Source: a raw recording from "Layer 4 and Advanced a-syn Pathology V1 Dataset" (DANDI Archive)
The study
Alpha-synuclein preformed fibrils, which seed Lewy-like aggregates, were injected into mouse primary visual cortex (V1). Neuronal calcium was imaged there in vivo, in layer 4 at 3-6 months after injection and, in a different mouse line, at an advanced stage of pathology.

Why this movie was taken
It is one of many recordings made to follow V1 activity after injection, and was not chosen for what it shows. It is a spontaneous activity run in a live Scnn1a-Cre:GCaMP8s mouse, 3 months after injection; the file does not say whether fibrils or control. Two-photon imaging shows GCaMP8s, a calcium indicator mainly in layer 4 excitatory neurons that brightens when they fire; it does not label aggregates. Left: fluorescence, fixed contrast. Right: dF/F in the same field, against each pixel's 30th percentile in this clip, black 0% to white +75%; fine speckle is noise, embossed edges are tissue motion. The excerpt (raw frames 1824-2423 of 3000, 10 Hz) has 150 frames, each averaging 4 raw frames (0.4 s), from 0 to 59.6 s. Frames were rigidly aligned and smoothed; bleaching was not corrected. Spatial scale is not recorded; orientation may be rotated or mirrored.

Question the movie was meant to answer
What spontaneous calcium activity occurs in this field, in which cells and when, and how does it vary over the minute?

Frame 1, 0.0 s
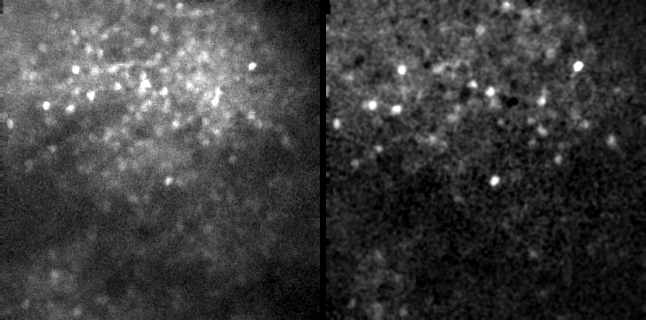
These are layer 4 excitatory neurons in the primary visual cortex of a live mouse, the main cortical recipients of visual input from the thalamus, embedded in a neuropil of their own and their neighbours' dendrites and axons. When such a cell spikes, voltage-gated channels admit calcium, GCaMP8s binds it and brightens, and the signal fades as pumps and buffers clear the calcium. With no stimulus programmed, firing reflects ongoing thalamic drive, recurrent excitation, local inhibition and arousal. The recording asks how that activity is distributed among cells and over a minute; aggregates are invisible here, and whether this mouse received fibrils is not stated.

The network is already active but sparsely so: roughly ten compact somata stand well above their own baselines, scattered among many dimmer labelled cells rather than clustered. The neuropil is raised too, by about 20-26% in the densely labelled upper half, probably reflecting summed activity in fine processes, though out-of-focus cells could contribute. One pair of adjoining spots near the centre of the labelled band lies below baseline, perhaps cells that are more active for most of the clip, or a slight focus shift. In the weakly labelled lower region few somata stand out, and poor expression or depth could hide firing there, but its background is also raised by roughly 12-18%, so the shared signal extends beyond the dense band. A single frame cannot tell whether these cells have just fired or are decaying.

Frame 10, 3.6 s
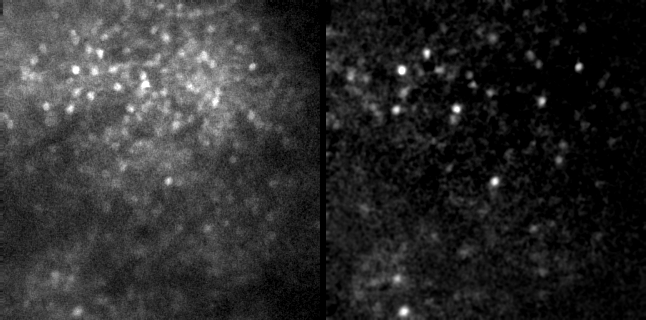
The shared background activity rises and then collapses, while a few neurons keep firing through it. Neuropil signal is raised across much of the field from about 1.2 to 2.4 s, including a brief diffuse patch in the weakly labelled region, then falls towards baseline by 3.6 s, most completely on the side with the long-bright cell near the edge of the band. This probably reflects a drop in common thalamic or recurrent drive, though a small focus shift could contribute.

The isolated soma below the band and a bright one within it stay elevated throughout. Since GCaMP8s signals from single spikes usually fade within a second, sustained or repeated firing is likely. The cell near the band's edge dims, and another bright at the start is lost, consistent with calcium clearance after firing slows. Others join late: two somata in the band by 3.2 s, one after a weaker early event, and two in the lower corner, showing that responsive neurons exist in that dim region.

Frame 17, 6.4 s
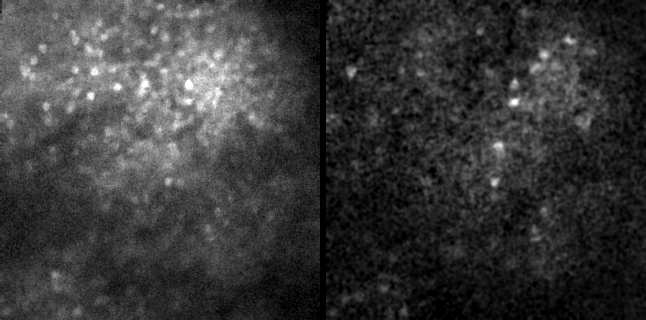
The shared background falls into a trough while a sparse set of neurons outlasts it, and the network then re-engages with largely different cells. Somata active at 3.6 s, including the two in the lower corner, fade by degrees while the neuropil sinks to or below baseline nearly everywhere at 4.8 s, yet about a dozen still stand clear of their surroundings, so the network is quieter, not silent. Such a widespread drop probably reflects withdrawal of shared drive. Somata stay sharp and in place, which argues against a focus shift, though a global brightness change could account for part of it.

One neuron in the dense part of the band is already active at 4.4 s and strengthens through 6.4 s. Its neighbour has fired by 5.6 s, then decays, its dim centre probably the nucleus, which largely excludes the indicator. Neuropil recovers first beside this pair and then more widely by 6.4 s, when further somata there and one nearer the isolated cell join. This suggests returning local recurrent or thalamic input, but the order does not show that the pair triggered it. The isolated soma dims, then partly recovers, bridging both episodes.

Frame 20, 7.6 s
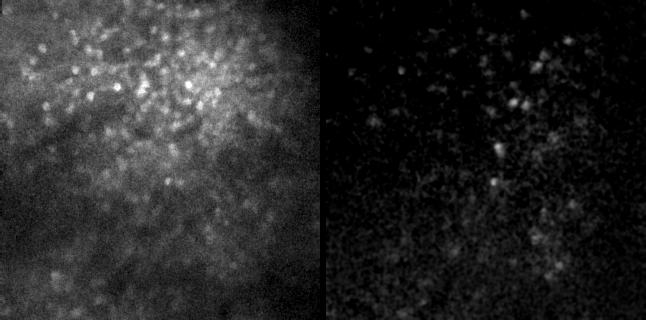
The re-engaged network peaks and collapses within about a second, again leaving a few neurons active as the shared signal drops. At 6.8 s the neuropil is at its strongest for this episode, though weaker than at 2.0-2.4 s, and a neuron beside the persistent one in the dense band switches on within one frame, then fades over 0.8 s: a fast rise and slower decay, as expected of a spike burst followed by calcium clearance. The soma near the isolated cell also peaks then, its signal now elongated, probably because an adjoining cell or process joined in.

By 7.6 s the neuropil of the labelled band lies near baseline, while the weakly labelled region falls less, staying about 10-13% up, and several faint somata there stay raised or newly appear. Shared drive has probably withdrawn mainly from the band, repeating the earlier trough. The cells keep their sharpness and positions, so a focus shift is unlikely to explain the fall, though general dimming may add to the fading of surviving somata, including the isolated cell.

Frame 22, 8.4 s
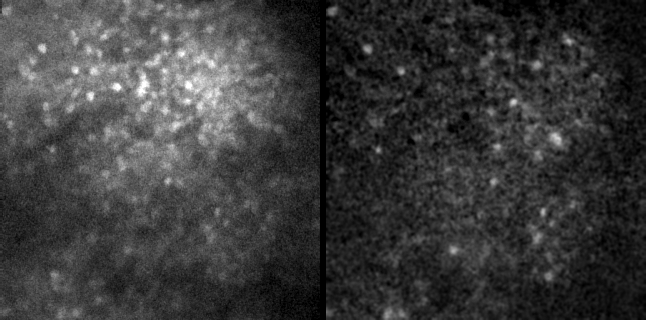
The shared signal returns within 0.8 s of the collapse, so this trough is a brief pause. Neuropil recovers first on the more densely labelled side of the band at 8.0 s, then across most of the field by 8.4 s, including the weakly labelled region. Thalamic or recurrent drive has probably resumed; a reversing focus or brightness shift could contribute, but the uneven return and selective changes among somata show that it cannot be the whole explanation.

The recruited set changes again. A signal at the band's flank, faint at 7.6 s, strengthens over both steps into a broad spot, probably a soma with an adjoining cell or process. A soma on the opposite side of the band and others near the lower edge also brighten. Meanwhile the elongated soma near the isolated cell and the smaller member of the dense-band pair fade even as the background rises, consistent with calcium clearance after firing slows. The pair's brighter member and the isolated cell persist, bridging another transition.

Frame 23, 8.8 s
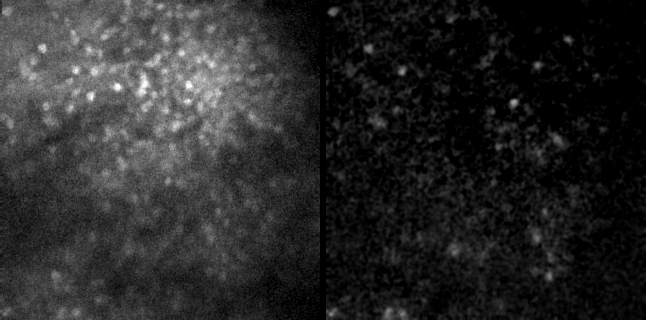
The shared signal collapses again within 0.4 s, cutting the recovery short, while several neurons remain active. Neuropil drops to about baseline across the densely labelled side of the band and the tissue beside it, but stays 10-13% above baseline in the weakly labelled region. Shared thalamic or recurrent drive may have lapsed. The fall is abrupt and reaches sparsely labelled tissue, so a brightness change could contribute, but the cells keep their sharpness and stay where they were, which gives no support to a tissue or focus shift.

The persistent dense-band neuron keeps almost all its contrast over its surroundings, so continued firing is likely. The broad flank spot dims by more than the background does, consistent with calcium clearance after a brief burst, and a soma just below the band fades out. Two somata on the opposite side and the lower-edge group stay raised. One broad spot on that opposite side brightens as a nearby small one vanishes, probably through new firing.

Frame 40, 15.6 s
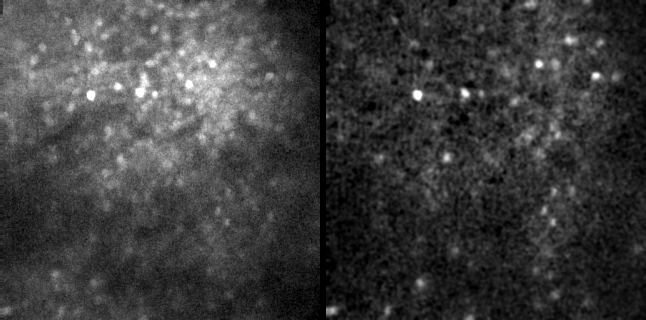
The active set turns over again, and this time the new neurons build up over seconds. Two somata near the top of the dense band light up by 10.0 s, and one of them outlasts the other to 12.0 s before fading. The persistent dense-band neuron weakens to about half its earlier contrast, dipping with the background but still standing out at 12.4 and 15.6 s. From 12.0 s a wider-spread set in the band takes over: one soma strengthens sharply by 13.2 s and is the brightest by 15.6 s, while three others climb more gradually. Such accumulation suggests repeated spiking that adds calcium faster than it is cleared.

These cells strengthen even as the background falls at 13.2 s, so their firing is not simply following the shared signal. That background swings repeatedly, with troughs at 9.6, 11.2 and 13.6 s and peaks between, and it moves in labelled and weakly labelled tissue together, so global brightness may contribute alongside any loss of drive. The broad rise at 15.6 s may be returning input: fine cellular detail keeps its strength while the diffuse signal rises, which fits neuropil better than a change of focus or illumination, and cells below baseline there may simply be quiet ones.

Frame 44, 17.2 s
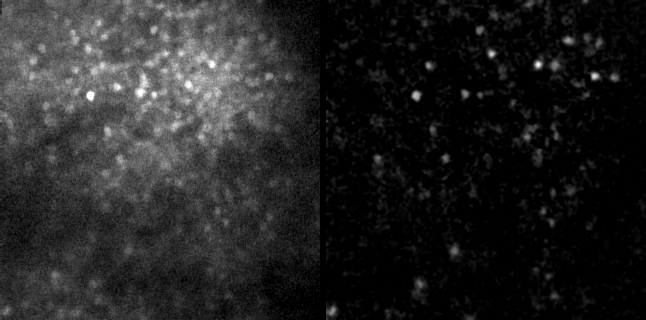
The shared signal drains away over about 1.6 s while a scattered set of neurons keeps firing, so activity goes from widespread to sparse. Neuropil lingers longest in a patch on the densely labelled side of the band, then the field returns to about baseline by 17.2 s. Common thalamic or recurrent drive has probably waned. Weakly labelled tissue falls too, so a brightness change may contribute, but the cells' fine detail is about as strong at 17.2 s as at 15.6 s, so it is mainly the diffuse signal that clears.

Three somata in the upper band join at about 16.4 s, one already faint at 16.0 s, and stay visible as their surroundings darken, so new firing is likely. An upper-band soma and a flank pair also persist, suggesting repeated spiking. The neuron that was brightest at 15.6 s dims but remains active, while its companion in the same row fades steadily, consistent with calcium clearance outpacing entry as firing slows. In the dim lower region, one soma strengthens by 16.4 s and persists.

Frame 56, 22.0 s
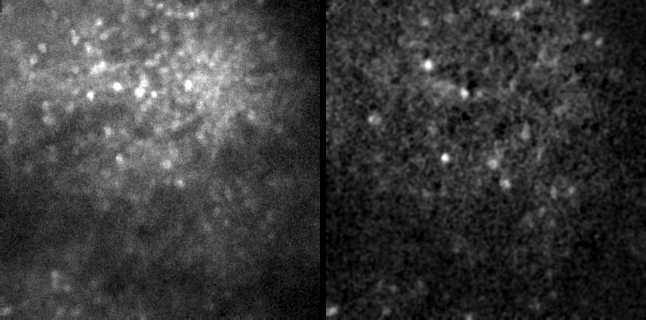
The network sinks into the deepest trough so far, then re-engages with a different set of neurons. After a small rebound at 18.0 s, the shared signal stays mostly below baseline from 18.8 to 20.4 s, bottoming out at 20.0 s. The upper-band and flank neurons active at 17.2 s fade over two to four seconds, slower than clearance after a single burst, so their firing probably tapered off. One soma in the central row brightens at 18.0 s and again at 19.2-19.6 s, when the background is low, and remains visible throughout, suggesting repeated spiking not tied to the shared signal.

Between 20.4 and 21.2 s a soma in the lower band that had faded rises abruptly and an upper-row soma re-emerges, while neuropil rises broadly. By 22.0 s both are strong, the upper one beside a diffuse patch, perhaps active processes, and two more lower-band cells join. Returning thalamic or recurrent drive probably contributes. Weakly labelled tissue also brightens, so a brightness change could add to the recovery, but most cells stay sharp. The few dark cells may be quiet ones standing out against raised neuropil.

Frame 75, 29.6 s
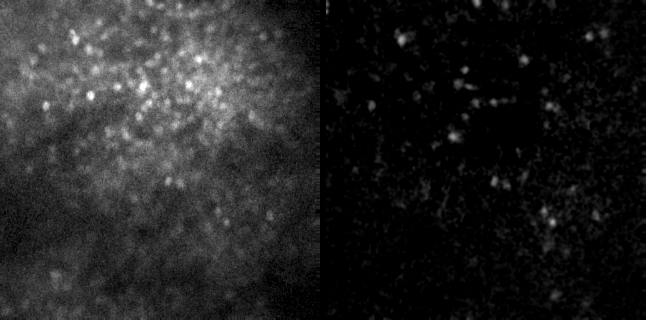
The shared signal climbs to its highest since the first seconds, falls away and fluctuates, while the active set turns over and assembles into a loose central group that persists for seconds. Neuropil peaks at 23.2 s, more in the band than in the lower corner, then drops sharply within 0.4 s. The neurons bright at 22.0 s decay gradually through this and have lost about half their signal or more by 24 s, consistent with slowing spiking and calcium clearance. Different upper-band cells join between 23.6 and 25.6 s; one stays strong through 28.4 s, suggesting repeated firing.

By 27.2 s several neighbouring central neurons are active together, and the isolated soma below the band, silent through most of the interval since about 10 s, fires again with them; some strengthen by 28.4 s. Shared input or local excitation could recruit such neighbours, but their timing cannot distinguish these.

At 29.6 s the background collapses to about baseline and the central group dims with it. The drop spares the weakly labelled region only slightly; a small pair there that had strengthened at 29.2 s stays visible, and a band neuron, diffuse earlier, becomes distinct. Withdrawal of shared drive is plausible. The streak-like row of signals suggests slight tissue motion, but the cells elsewhere stay sharp.

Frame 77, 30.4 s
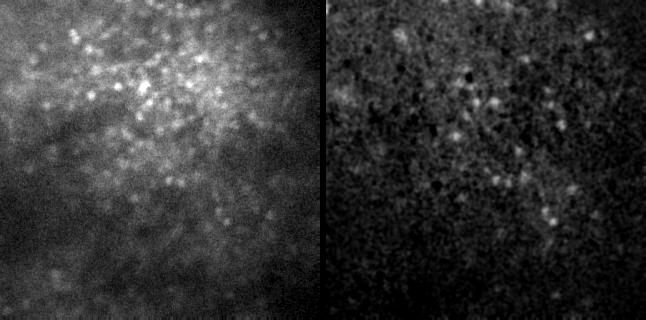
The shared signal bottoms out at 30.0 s and then rebounds within 0.4 s, and some of this swing is probably tissue moving slightly through or across the focal plane. As neuropil rises across the labelled band, several soma-sized spots within it drop below their own baselines, and fine cellular detail is slightly weaker than in neighbouring moments. Returning thalamic or recurrent drive would not readily darken scattered cells this way, whereas a shift would, although quiet somata also look dark against raised neuropil. The weakly labelled region rises as well, a little less than the band and least in the lower corner, so some real recovery of shared input remains possible.

One soma of the central group, two neighbours in the row above it and the small pair in the dim region stay visible through both the trough and the rebound, so their calcium is probably still elevated by continued firing. Another central soma nearly drops out at 30.0 s and starts to recover. The row's earlier streak now resolves into two compact somata, supporting slight motion as its cause. A flank soma, faint at 30.0 s, strengthens, and another appears below it; new firing or refocusing could explain either.

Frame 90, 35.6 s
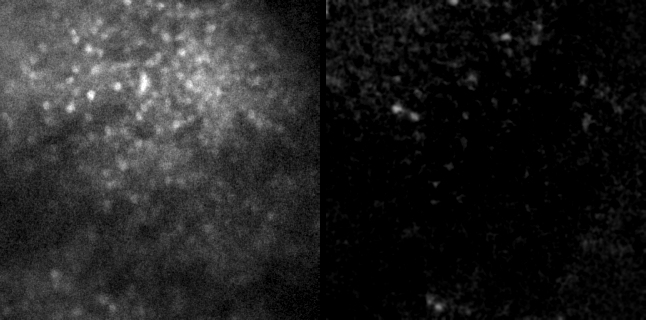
The network keeps a central neuron active while flank neurons and the neuropil around them light up, then its shared signal falls back to about baseline. A soma of the central group brightens sharply at 30.8 s and stays strong through 32.8 s, too long for a single spike, so it probably fired repeatedly. Meanwhile the small pair in the dim region fades. A flank soma peaks at 30.8 s and again at 32.8 s, and another above it is bright from 33.2 to 34.8 s. From about 32.4 s the neuropil on this flank rises, reaching 25-34% at its peaks, some 15-20 points above the opposite side, so much of this input is local.

The background falls at 34.0 s, rebounds at 34.8 s and falls again by 35.6 s. At 34.4 s the whole image smears briefly, so tissue moved, and dimming or brightening of individual cells around then, including the central soma and the lower flank soma, cannot be read as firing alone. The final dimming may also include calcium clearance and loss of thalamic or recurrent drive. Yet a pair at the band's opposite edge newly brightens at 35.6 s, and a soma near the lower margin, lit since 34.8 s, persists, so some firing probably continues outside the shared signal.

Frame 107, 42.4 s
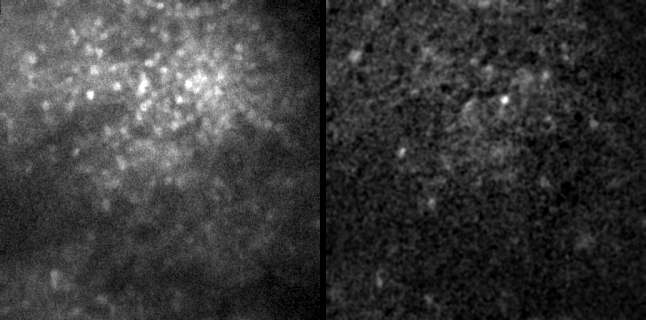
The network passes through another deep trough, nearly as low as at 20.0 s, and then recovers over about five seconds, much more slowly than the abrupt swings seen earlier. At 36.8 s almost the whole field is below baseline and the pair bright at 35.6 s has faded, although the lower-margin soma and a few others remain visible. By 38.0 s single neurons return ahead of the general background: one in the band, which fades by 41.2 s, and two that last to 42.4 s, one at the upper flank and one below the band. A diffuse patch on the densely labelled side also appears early and persists, probably active processes or out-of-focus cells.

One soma in the dense band is faint at 39.6 s, clearer from 40.0 s and brightest at 42.4 s, suggesting repeated spiking. Another, just outside the band, brightens from 41.2 s. Gradually returning thalamic or recurrent drive, perhaps with arousal, could explain the recovery; weakly labelled tissue rises too, as a signal shared through the neuropil would. The cells stay sharp, so a focus shift is not needed. Dark soma-sized spots at 42.4 s may be quiet cells outlined by the raised neuropil, and an edge-like streak leaves slight motion possible.

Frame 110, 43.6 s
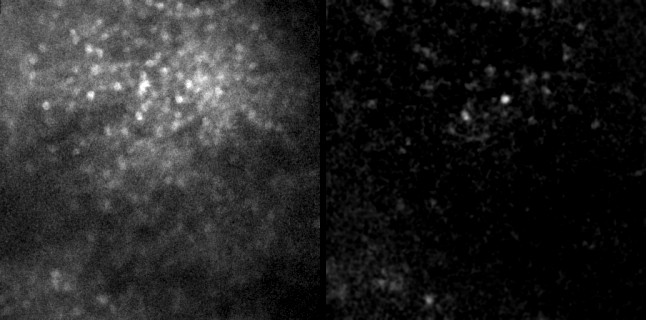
The shared signal drains away within about 0.8 s, ending the slow recovery and leaving a few neurons active. Neuropil is still high at 42.8 s, then falls to about baseline across most of the field by 43.6 s, while the lower corner of the weakly labelled region stays about 10% up. Thalamic or recurrent drive may have lapsed, and a brightness change could contribute since sparsely labelled tissue darkens too. The uneven fall argues against brightness alone.

The dense-band neuron that built up until 42.4 s stays bright throughout, so it is probably still spiking repeatedly. The upper-flank soma and the one below the band fade before or during the collapse, consistent with calcium clearance as firing slows, although the general dimming adds to it. Near the dense-band neuron, a compact soma stands out by 43.2 s and holds as the background falls; it lies where the central neuron fired at 27-35 s, so that cell has probably resumed firing. A lower-corner soma strengthens against the falling background, making local firing likely there.

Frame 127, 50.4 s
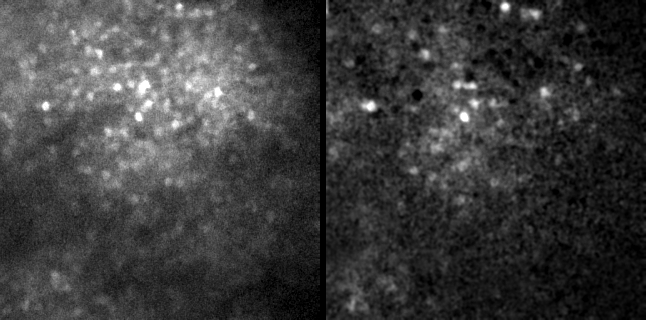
The network falls into the deepest trough so far, marginally below that at 20.0 s, then re-engages over several seconds around a small, long-lasting set of neurons. At 44.8 s almost the whole field is below baseline, weakly labelled tissue included, although somata remain sharp. Loss of thalamic or recurrent drive is possible, but the cells' own detail dims by about a tenth as well, so a global brightness change probably adds to it.

The compact central soma visible since 43.2 s survives the trough, strengthens by 47.2 s and stays bright to 50.4 s, so repeated firing is the best explanation. The dense-band neuron decays slowly, to about a third of its peak by 45-46 s and into the background by about 50 s, as an upper-band soma and one at the top margin brighten. The upper-band cell dims by 50.4 s despite rising neuropil, consistent with calcium clearance, while a flank soma builds from 47.2 s.

Neuropil rises most below the central group at 50.4 s, probably reflecting renewed local input. Of the dark soma-sized spots in the band, one persists from about 46 s at the position of the neuron that was brightest at 15.6 s, so it is probably a cell that has fallen quiet rather than a sign of refocusing.

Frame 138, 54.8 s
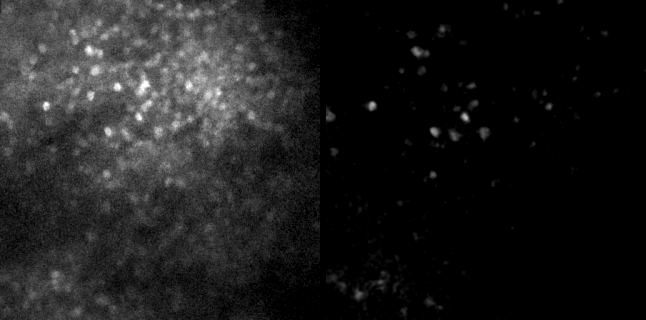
The network turns over its active neurons again around one persistent cell, then its shared signal falls into one of the deepest troughs. The central soma stays above baseline throughout, so repeated firing is likely. By 50.8 s its upper neighbour and a soma below the band brighten sharply. Both dim by 52.0 s, consistent with brief bursts and calcium clearance, although the background falls then too.

After a partial rebound, three somata just below the central one emerge from 52.8 to 53.2 s. The outer one nearest the flank strengthens by 54.0 s while the background falls, making new firing likely, and an upper-band pair also builds up.

By 54.8 s neuropil is below baseline almost everywhere, yet these cells and the isolated flank soma remain visible. Shared drive may have lapsed, and weakly labelled tissue darkens too, so a brightness change could contribute; somata stay sharp and in place and lose little of their contrast, so mainly the diffuse signal has gone. The lower corner stays slightly higher than the rest. The dark spot noted earlier lifts slightly by 53.6-54.4 s, when that cell may be regaining a little activity.

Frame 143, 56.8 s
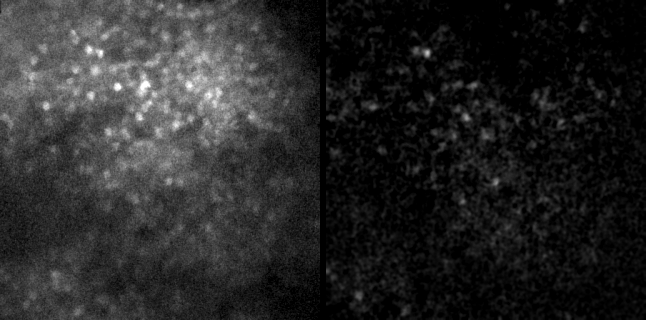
The network sinks further into its quietest state of the clip so far, then partly recovers in one abrupt step. From 54.8 to 56.0 s the group just below the central neuron, the upper-band pair and the lower-corner patch fade progressively while the background is already below baseline. This staggered decline suggests that firing tapers off and calcium is cleared, although general dimming adds to it. The isolated flank soma fades more slowly and is barely visible by 56.4 s. The central neuron weakens but outlasts nearly all the others, so it is probably still spiking, at a lower rate.

By 56.8 s the background returns to just above baseline within 0.4 s, a little more in weakly labelled tissue (about 8%) than in the upper, densely labelled part of the band (2-3%). Resumed thalamic or recurrent drive may contribute, as may a brightness change; breadth alone does not decide between them, because neuropil activity in mouse V1 is coherent over at least 200 µm (PMC5519560, layer 2/3). New firing is more convincing in the smaller upper-band partner, which now outshines its neighbour, and in the isolated soma below the band, which had shown little activity since about 34 s.

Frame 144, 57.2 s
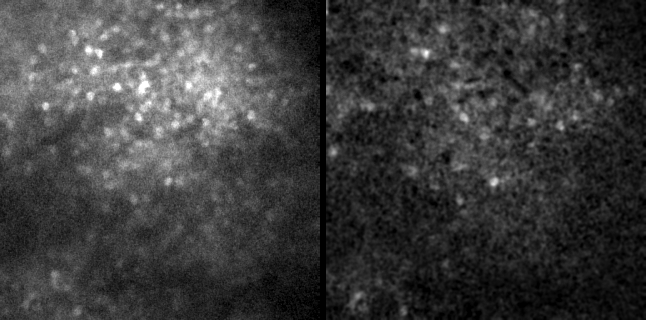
The shared signal completes its rebound within 0.4 s, most probably as neuropil activity returns. Background rises to about 15-22% across the field, now including the upper, densely labelled part of the band, which lagged at 56.8 s. Thalamic or recurrent drive is probably returning, perhaps with arousal. The labelled cells keep their sharpness and positions, so little of the step can be tissue movement, though a brightness change could add a part. Dark soma-sized spots are no commoner than at other moments of similar background, as expected of quiet cells outlined by brighter neuropil; thin dark streaks, one beside a bright counterpart, leave slight local motion possible. A lower-corner soma changes from a compact spot to a ring-like shape, its indicator-poor nucleus probably showing.

The isolated soma below the band stays compact and doubles in strength, so it is probably still firing. The smaller upper-band partner and the central neuron also remain bright. Two somata toward the flank and one at the opposite edge become clearer, probably through new firing.

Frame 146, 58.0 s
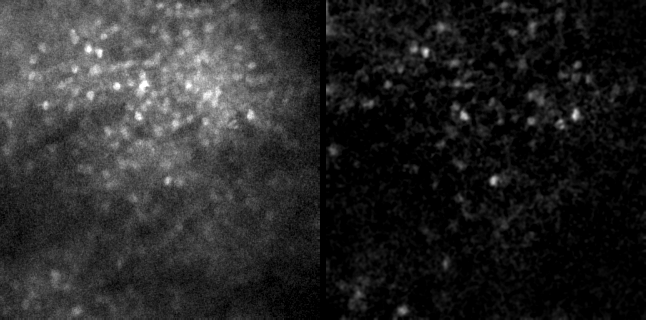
The network's shared signal drains away again over 0.8 s, reversing the rebound, while a sparse set of neurons remains active. Neuropil falls in two steps, from about 18% to 5% above baseline by 58.0 s, in labelled and weakly labelled tissue alike. Thalamic or recurrent drive may have lapsed. A fall this broad leaves a brightness change possible, and the cells match their neighbouring frames slightly less well than usual, so some tissue motion may contribute.

Two neurons strengthen against this fall, making new firing likely: a flank soma that holds through the first step and brightens in the second, and a lower-margin soma that brightens mainly in the second. A soma beside the flank cell looks split, so local motion may still distort signals there. The central neuron and the upper-band pair persist, probably through repeated spiking. The isolated soma below the band strengthens further to 57.6 s, then dims, and the lower-corner patch fades; calcium clearance and the general dimming could both contribute.

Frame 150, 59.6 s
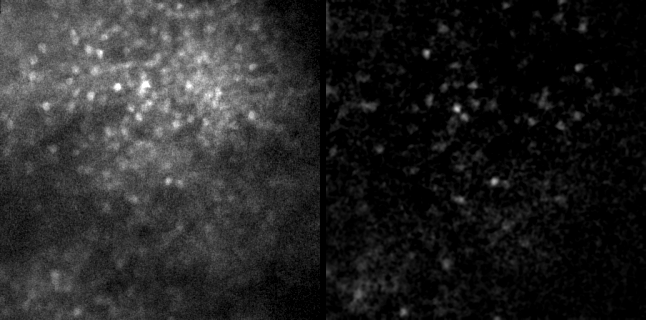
The network falls into another trough at 58.8 s, shallower than those at 44.8 and 56.0 s, and begins to recover before the clip ends, with activity passing between neighbouring neurons. Neuropil falls below baseline almost everywhere while scattered somata stay sharp. It then returns partway, more in the weakly labelled region, where the lower corner reaches about 11%, than on the densely labelled side of the band, which stays near baseline. Resumed thalamic or recurrent drive could contribute; the drop takes in weakly labelled tissue, so a brightness change is plausible there, but the uneven return argues against it as the whole cause.

The central neuron fades while a soma just above it strengthens over the last two steps, far more than its surroundings, so new firing there is likely. That soma lies close to where a neuron fired at 0.4 and 3.6 s, so probably the same cell has become active again. The flank soma decays steadily, consistent with calcium clearance. The split-looking cell beside it becomes ring-like at 58.8 s, so an indicator-poor nucleus may explain part of that appearance. One member of the upper-band pair and the isolated soma below the band persist to the end, probably spiking repeatedly. The minute thus closes as it began, with sparse neurons outlasting an unstable shared signal.

